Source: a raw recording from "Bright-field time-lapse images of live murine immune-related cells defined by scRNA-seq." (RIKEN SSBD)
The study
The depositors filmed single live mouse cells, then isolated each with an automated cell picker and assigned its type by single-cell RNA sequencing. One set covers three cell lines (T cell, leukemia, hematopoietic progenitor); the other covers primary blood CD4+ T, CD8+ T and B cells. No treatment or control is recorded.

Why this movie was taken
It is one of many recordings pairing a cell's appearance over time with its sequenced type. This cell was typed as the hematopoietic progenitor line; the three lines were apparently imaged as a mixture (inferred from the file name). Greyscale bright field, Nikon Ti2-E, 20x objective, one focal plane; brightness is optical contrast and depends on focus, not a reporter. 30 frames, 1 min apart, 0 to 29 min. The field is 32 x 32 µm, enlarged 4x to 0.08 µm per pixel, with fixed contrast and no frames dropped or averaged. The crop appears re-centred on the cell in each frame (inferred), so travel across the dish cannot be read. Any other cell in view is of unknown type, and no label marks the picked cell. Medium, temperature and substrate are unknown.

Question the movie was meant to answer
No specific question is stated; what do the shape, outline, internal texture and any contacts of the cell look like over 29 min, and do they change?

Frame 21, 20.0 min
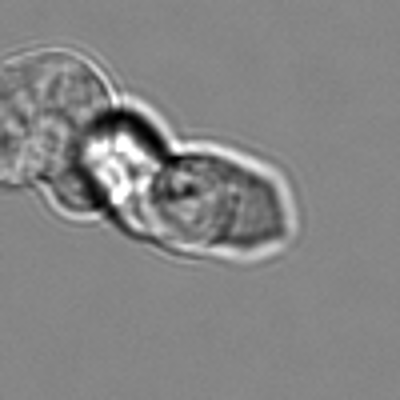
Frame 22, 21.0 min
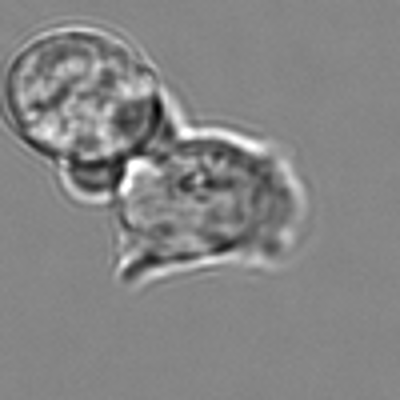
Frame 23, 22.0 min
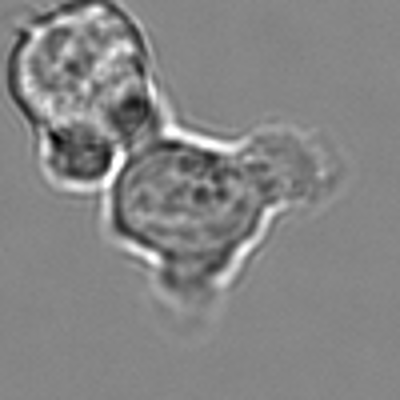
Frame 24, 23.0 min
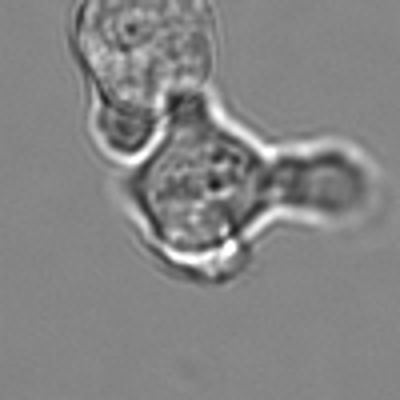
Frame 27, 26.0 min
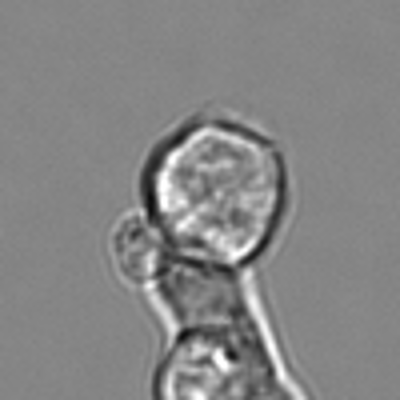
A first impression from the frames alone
The front that seemed to lose may have set the new axis. Seen: at 22 min two sheets point almost at right angles, a larger one (about 7 µm) with dark granules at its base and a smaller flank sheet. At 23 min the larger becomes a thick finger 4-5 µm wide, and the flank sheet collapses to a bright folded rim with a knob. By 24 min the finger is gone and the ragged front points much nearer the direction of the collapsed flank sheet. The notes called this one front winning but did not ask which. Inference: fold and knob may mark a high-turnover site that restarts, while the larger sheet fails once it fills with cytoplasm or lifts off the dish. Size, persistence and nearby granules would then be poor predictors of the winner. The crop does not appear to rotate, but the cell body itself could have turned within the unsampled minute.

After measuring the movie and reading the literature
A collapsed front's side becomes the new front
In one event in one cell, the larger of two fronts became a finger and vanished, and a minute later the cell faced roughly the way the smaller, collapsed front had pointed; one-minute filming cannot show whether that front restarted, the finger swept round, or the cell body turned.

One event in one cell was counted. The test that would decide what happened, an internal marker of rotation, was run and is uninformative; actin, substrate contact and sub-minute timing were not recorded.

A polarised cell tethered by its rear to a round neighbour shows two thin sheets at 22 min, about 108° apart. The rightward one is larger by 1.2-1.8 times in 9 of 9 settings, though rough hand polygons gave near equality. At 23 min it is a blurred finger reaching 13.4 µm from the centre, while the flank sheet has shrunk to a bright rim and knob. At 24 min the finger is gone and the ragged front points to 68-79°, which is 73-84° from the finger, 13-24° from the old flank sheet and 0-9° from the knob. The first reader's observation stands. A corner at 35° and a long axis of 63° keep the match from being clean.

The cause is open. The tail's attachment hardly changes direction between 23 and 24 min (-104° to -101°), and the new front lies almost opposite it. In 18 earlier frames the front lay a median of 18° from that direction and at most 54°; the finger was about 81° off, the flank sheet about 30°. Alignment with the tail would therefore pick the same winner without any special fold. Landmark error weakens this: the 18-frame maximum reaches 78° in 8% of jittered trials, and opposition is partly built into an elongated cell.

Rotation remains possible. Matching the interior from 22 to 24 min favours turns of 45-70°, against my reading, but the scores fall among those of unrelated frames, although the method recovers artificial turns. The finger may also have swept into the new front. A swing of 70° or more occurred in 1 of 15 earlier one-minute steps, so a chance match is not remarkable. Blur shows only loss of focus, not lift-off.

Identity is uncertain: the crop appears centred on the round neighbour at 0-1 and 25-26 min, and the three other progenitor movies show round cells like it. The claim is limited to this cell, of unconfirmed type. None of five other movies offers a comparable contest.

The record has no paper text and none was found. The nearest work, PMC10150694, shows that competing neutrophil fronts decide late without amplifying early asymmetry, and that most light-reversed cells first retract the losing front fully. What is left is an unconfined example with a possible, unseen restart. Re-centring and enlargement would not create the shapes; coarse timing and one focal plane could create the impression of a collapse and restart.

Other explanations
1. Finger swept or merged into the new front (about 25%). For: nose at 35° and long axis 63° lie between finger and fold, and a dark ridge runs from nose to tip. Against: the ragged edge is mostly at 68-79°. 2. Body turned, carrying the finger round (about 20%, raised after the added test). For: from 22 to 24 min the best-matching turn is 70°, 45° and 70° in three settings, and from 23 to 24 min a 55-95° turn scores above no turn in 2 of 3 settings (0.42 v 0.31, 0.27 v 0.25, 0.29 v 0.30). Against, or neutral: these scores (best 0.32-0.47) lie in the range given by unrelated frame pairs (0.33-0.47), and the best 23-24 min angle is unstable (-95°, -110°, -35°), so the test decides nothing. The neck direction is nearly fixed, and the darkest granule, if the same one, keeps its bearing from the neck (70° then 75°, from coordinates), but it lies near the centre and cannot exclude spin. 3. Fresh front owing nothing to either site (about 10%): allowed by 1 min sampling. 4. The fold is a special high-turnover site that restarts: a version of the best explanation for which there is no direct evidence.

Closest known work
PMC10150694 (opened, excerpts), nearest: HL60 neutrophil-like cells with two fronts in forked channels decide late, with no evidence that pre-existing asymmetries are amplified; 71% of light-reversed cells retracted the losing front fully before reversing. Same: two fronts, one retracts, and a retracted site can be made to restart. Differs: confined channels, many cells, reporters, light-driven reversal; in asymmetric forks cells preferred the wider branch. Left as new: only an unconfined, tethered example with a possible unprompted restart, which is not shown. PMC2920832 (opened): a Dictyostelium pseudopod is either retracted or maintained by inflow of cytoplasm; here a thick finger vanished. PMC7265309 (opened): dendritic cells retract competing protrusions where microtubules depolymerise, remote from the organising centre; no microtubule data here. PMC5614560 (opened): neutrophil pseudopods are thin sheets, larger and more numerous during turns. PMC12088397 (opened): model in which pseudopods compete for actin. PMC10553818 (opened): local inhibition at a neutrophil front prevents locking on one direction. Not opened: PMC2729408, PMC7465517.

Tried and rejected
Interior texture registration: the method recovers known turns of 0°, 35° and 75° of frame 24, even with added noise (9 of 9, scores 0.50-1.00), but real consecutive frames score only 0.32-0.48, like unrelated frames (0.33-0.47). I therefore withdraw my earlier statement that the 22-23 min peak was a useful control, and no longer call rotation merely unlikely. Automatic outline: includes the halo and joins the neighbour. Granule tracking: one tentative match only, so no spin angle. Hand-polygon areas: replaced by the threshold scan, but reported because they gave near equality.

